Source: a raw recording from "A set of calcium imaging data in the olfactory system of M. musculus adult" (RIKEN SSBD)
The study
Two-photon GCaMP imaging in living adult mice of sensory neurons, their axon terminals in olfactory bulb glomeruli, and mitral/tufted cells, comparing activity during different nasal airflows and during odors at several dilutions.

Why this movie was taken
It is one of a series, the trial with amyl acetate 1:100000 and periodic airflow (one artificial sniff per 0.6 s); a continuous-airflow counterpart exists. Odor, dilution and airflow are inferred from file labels, the sniff period also from the series' signals. The cells are mitral/tufted, with dendrites in glomeruli inferred; the GCaMP variant is not recorded. Both panels show the same 509 x 24 µm strip (0.66 µm per pixel, enlarged 3x). Top: fluorescence in gray, lightly smoothed. Bottom: dF/F against the mean of 41-46 s, with 4 µm blur: black no change, red +30%, yellow +80%, white +150% or more, blue -25%, cyan -50%. The 188 frames are 0.106 s apart, each the mean of 3 scans, covering 41.0-60.8 s of a 315 s recording. Stimulus times are not recorded; the first of six odor presentations is inferred to start at about 48 s. There is no breathing trace and no motion or bleaching correction. The recording was not chosen for what it shows and may be uneventful.

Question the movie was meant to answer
Does fluorescence in this strip change around the inferred odor time or with the sniff cycle, and if so where and when?

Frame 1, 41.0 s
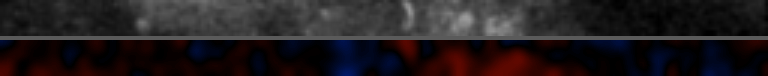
Mitral and tufted cells of the olfactory bulb carry odor information to the cortex, and GCaMP here reports their calcium, which rises with spiking and dendritic input. Each cell typically sends a primary dendrite into one glomerulus, where axons of sensory neurons sharing one odorant receptor excite it and local interneurons restrain it. The brightest part of this strip, a patch with rounded spots beside a short curved process, is probably dendritic tuft within one or more glomeruli. A dimmer, diffuse zone lies to one side and a dark stretch to the other, perhaps because less labelled neuropil crosses the focal plane there.

Each artificial sniff can drive these cells even without odor: in other work, sensory neurons and bulb output neurons lock to the sniff rhythm in the absence of odor, probably in part because sensory neurons also respond to mechanical stimulation (PMC7378796). The trial asks whether very dilute amyl acetate adds to, or retimes, that rhythm; about six frames cover each 0.6 s cycle.

Now, some 7 s before the inferred odor, the network is in its baseline state. Calcium signal in the bright patch is only slightly above its own 41-46 s mean, by about 5% on average and 10-15% at a few spots, while small rises and dips are scattered elsewhere. The patch could be caught in an active sniff phase, but one frame cannot separate that from noise or slight tissue movement.

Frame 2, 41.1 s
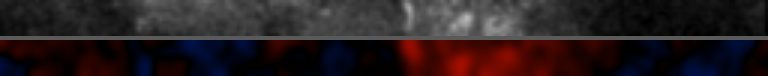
The dendrites in the bright patch now carry more calcium together. In one 0.1 s step the patchy rise has filled in to an almost continuous one of about 12% on average, reaching 20% in places, over about 120 µm, and it stops abruptly at the short curved process, which takes part. The dimmer zone beyond that process and the dark stretch on the other side show only scattered small rises and dips. That boundary fits shared input: tufts within a glomerulus receive the same sensory axons and are electrically coupled, so they tend to rise together. Mouse glomeruli have a median effective diameter of about 78 µm (PMC12686850), so this could be one large glomerulus or two neighbors.

With no odor expected yet, a sniff-driven volley is a plausible cause, with calcium still climbing. Sideways tissue movement would more likely pair rises with dips at the edges of bright structures, but a small focus shift remains possible. Only a repeat about 0.6 s later would tie this to the sniff.

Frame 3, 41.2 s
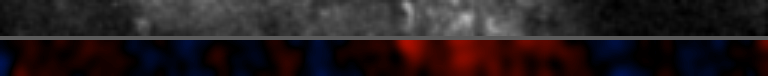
The dendrites in the bright patch still hold raised calcium, but the rise has stopped building and is becoming uneven. The signal stays about 10-12% up at the curved process and around the neighboring bright spots, reaching 20% at its strongest point, while the side toward the dark stretch has slipped from about 13% to 8%. The boundary at the curved process persists, with no matching rise in the dimmer zone, so the elevation still looks local to this patch.

If this is a sniff response, sensory drive may be passing its peak, with interneuron inhibition probably helping to end it. The uneven fall could mean that two glomeruli or separate cells' tufts are relaxing at slightly different times. The difference is only a few percent, however, so a single frame cannot separate such staggering from noise or slight tissue movement.

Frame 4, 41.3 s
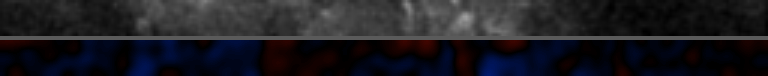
The shared calcium rise in the bright patch has collapsed, leaving its dendrites at about baseline. The curved process and the spots beside it are back to zero on average, while the side toward the dark stretch, already the first to fall, is about 4% below, with small areas 10% down. The sharp edge at the curved process has gone with the rise, since the dimmer zone next to it is also at baseline and the far part of that zone is only about 4% low.

If this was a sniff response, sensory drive has ended and calcium is being pumped out, probably helped by inhibition from interneurons. A loss of about 10% of baseline in 0.1 s is quick, but within reach of the faster GCaMP variants. The same structures stay in place, arguing against a sideways shift, yet a slight focus change could also dim the patch. A return near 41.7 s would favor the sniff.

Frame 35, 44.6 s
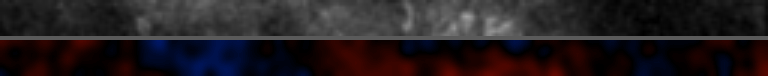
The network is still at pre-odor baseline, but the dendrites in the bright patch have gone through a regular cycle ever since the first rise. After falling to about 14% below their mean at 41.4 s they rose again at about 41.7, 42.4, 42.9, 43.5 and 44.2 s, with highs of 5-15% and lows of 11-17%. Repeats every 0.6 s match the artificial sniff, so rhythmic airflow is the likely driver. At 44.6 s the patch is climbing out of its latest low, from about -14% at 44.4-44.5 s to just above its mean.

The far part of the dimmer zone follows no such rhythm. It was a few percent up at 44.4 s and is about 5% down now, with a brief rise near 44.0 s, more like irregular activity of its own than a mirror image of the patch. Structures do not shift sideways with the cycle, and fine detail in the patch dims only in proportion to its overall signal, as expected if calcium changes. A small movement in depth is still possible.

The curved process is not an absolute boundary, because a weak rise of about 4% now reaches some 60 µm past it.

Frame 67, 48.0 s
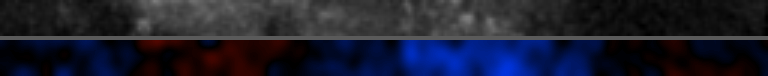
The network shows no odor response yet at about the inferred onset; the sniff-period rhythm in the bright patch simply continues. Dendrites there peaked every 0.6 s from 44.7 to 47.7 s at about 8-13% above their mean and dropped to about 9-18% below it in between. At 48.0 s they are in one of these lows, about 17% down. Odor-evoked inhibition is a weak explanation, because the fall was under way by 47.9 s and earlier lows were as deep.

In the trial with continuous airflow the same patch lacks this 0.6 s rhythm, so the rhythm depends on the pulsed flow. Airflow could act through sensory neurons or by moving tissue, but movement is the weaker account. The curved process and the bright spots look softer in the low only because they are dimmer, their positions do not change, and the far dimmer zone in the same strip, now just 3% up, does not follow the cycle. Sniff-driven calcium that rises and is cleared within each cycle is therefore the better reading, although a purely local movement in depth cannot be excluded.

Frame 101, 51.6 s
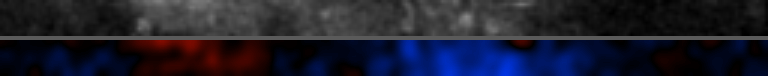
The mitral and tufted dendrites have given one large, brief response, most likely to the odor. Still in a low at 48.5 s, the bright patch and the nearer dimmer zone rose together to about 28% at 48.6 s and above 100% a tenth of a second later. The patch peaked at about 127% near 48.9 s, dipped to about 72% at 49.2 s, peaked equally near 49.4 s, made a third, weaker hump of about 44% at 50.0 s and was back at baseline by 50.3 s. Signal above 30% spanned some 185 µm, more than one typical glomerulus.

The regions did not respond alike. The nearer dimmer zone almost matched the patch at first (108%), but fell to 24% between the peaks and had practically ended by 49.9 s, without the third hump. The far dimmer zone rose only 20-26%, its second peak about 0.2 s after the patch's. The dark stretch hardly changed. Separate glomeruli with different sensitivity and inhibition would explain this. The steep spread across fixed structures rules out movement as the main cause.

The peaks are about one sniff apart, but the continuous-airflow trial has two maxima at nearly the same times, so pulsed odor delivery may set them.

The sniff rhythm then returned with weak peaks, at most a few percent above baseline, so reduced excitation or added inhibition may linger. At 51.6 s the patch is about 15% low. A thin process at its dark-side edge, seen only faintly and on and off before, stays bright from about 50.2 s, suggesting longer-lasting activity in one dendrite.

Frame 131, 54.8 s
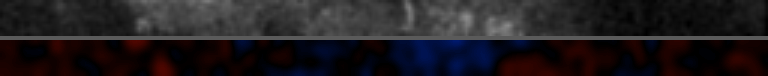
The bright patch is recovering its full sniff rhythm after the large response. Its dendrites reached only about 1-4% above baseline on the sniffs from 51.9 to 53.1 s, then peaked at 11% at 53.7 s and about 8% at 54.4 s, in the range seen before odor. The lows, about 15-19% below the mean, stayed close to their usual depth. The rising phase was therefore weakened for some 3 s after the response, which fits sensory neurons that had adapted, interneurons that still restrained the tufts, or both. At 54.7 s the patch was about 17% low and by 54.8 s it was most of the way back.

The far dimmer zone keeps its own irregular course. It was up by about 13% at 51.8 s but slightly low at 54.6 s while the patch was also low, so the two regions are not tied in opposition.

The thin process at the patch's dark-side edge stayed brighter than its surroundings until about 54 s and then faded. It does so over nearly the same seconds in the continuous-airflow trial, so drift is an unlikely explanation; a cell whose odor-triggered activity outlasts the main response would fit. The dark stretch is faintly raised, but too weakly to call a response.

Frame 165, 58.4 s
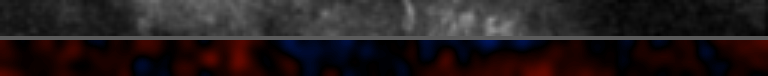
The bright patch is back to its pre-odor routine about 10 s after the inferred onset, with no sustained odor response. Its dendrites peaked on every sniff at about 8-15% above baseline and fell to about 9-18% below it, as before odor, and the timing within the 0.6 s cycle is also unchanged. The odor therefore evoked a brief response but did not lastingly strengthen or retime the sniff rhythm. The latest low, about 15% at 58.2-58.3 s, gave way to a level just above the mean by 58.4 s.

A region-wide recovery within 0.1 s requires fast, synchronous calcium entry, which sensory axons driven by one puff of air could supply; the onset of the odor response was steeper still. The curved process and bright spots regain contrast as signal returns, but only in proportion to brightness, so that change is not evidence for movement through focus.

The far dimmer zone was about 5% up around this low. It also rose by about 9% at 55.1-55.2 s, and over the whole recording its changes are unrelated to those of the patch, which fits irregular activity of a separate glomerulus. The dark stretch shows no clear response.

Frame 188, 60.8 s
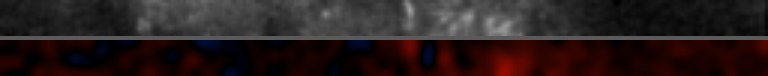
Almost 13 s after the inferred odor onset, the network still cycles as it did before odor. Dendrites in the bright patch fell about 13% low at 60.6 s, roughly four sniff periods after the low at 58.3 s, and by 60.8 s were about 3-10% above their pre-odor mean, with up to 17% at one spot.

This recovery is staggered: tufts on the dark-stretch side had largely rebounded by 60.7 s, while those around the curved process stayed low until 60.8 s. A small lead of that side, about 20-40 ms on average, runs through the cycles before and after odor. Two glomeruli or cell groups driven at slightly different sniff phases would explain such a constant order; a consistent tilt of the tissue is a less likely alternative, since structures do not shift with the cycle. The far dimmer zone stayed near baseline.

The dark stretch is about 5% raised, but it is too dim and has drifted too slowly for that to count as an odor response. Overall, the strip shows a sniff-period rhythm that is probably mostly calcium, interrupted by one large and brief response shortly after the inferred odor onset.

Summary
Mitral and tufted cells relay sensory input from glomeruli to the cortex, and local interneurons shape their firing. Before odor, GCaMP signal in the bright patch, probably dendritic tufts, cycled every 0.6 s between about 11% above and 15% below its mean (dF/F with detector offset included, so the true swing is larger). The dimmer zone next to it followed weakly and the far dimmer zone did not.

Between 48.5 and 48.7 s the patch and the nearer dimmer zone rose steeply together. The patch reached about 127% near 48.9 and again near 49.4 s, made a weaker hump of 44% at 50.0 s, and was at baseline by 50.3 s. The likely cause is odor-driven sensory input. Sniff peaks then stayed within a few percent of baseline until about 53 s, regained their pre-odor size by 53.7 s, and continued unchanged to 60.8 s.

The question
The movie answers it well. Fluorescence rose at about 48.6 s, some 0.6 s after the inferred onset, for about 1.6 s. Signal above 30% covered some 185 µm, the bright patch with its fringe and most of the nearer dimmer zone; the far dimmer zone rose only 20-26%, and the dark stretch hardly at all. A similar response at the same time in the continuous-airflow trial supports odor as the cause, although stimulus times were not recorded and each movie covers one presentation.

The sniff rhythm is strongest in the bright patch and is absent with continuous airflow, so it depends on pulsed flow. Structures do not shift sideways with it and fine detail dims only in proportion to brightness, which favors calcium. Local movement in depth is not excluded. In other work, tufted and mitral cells lock to sniffing without odor (PMC7378796), though responses to inhaled clean air were uncommon in anesthetized mice (PMC6597857).

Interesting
1. The two main maxima are about one sniff apart, yet occur within 0.05 s of the same times under continuous airflow, so pulsed odor delivery or circuit dynamics may set them. The third hump is much weaker there, and may need a sniff. My confidence is moderate. Recorded odor concentration and airflow would decide.

2. Regions differed. The nearer dimmer zone fell further between maxima and ended earlier than the patch, and under continuous airflow it reached only about 39% against 117%; the far zone then did not respond. Pulsed flow may recruit less sensitive glomeruli. My confidence is moderate, from one trial each; compare all six presentations.

3. Sniff peaks were weak for about 3 s after the response while lows barely deepened. Sensory adaptation or lingering inhibition could do this; blocking inhibition would test it. Over the same seconds a thin process at the patch's edge stayed about 30% brighter, in both trials, suggesting one cell with prolonged activity. My confidence is low to moderate. A calcium-insensitive reference would exclude focus changes.

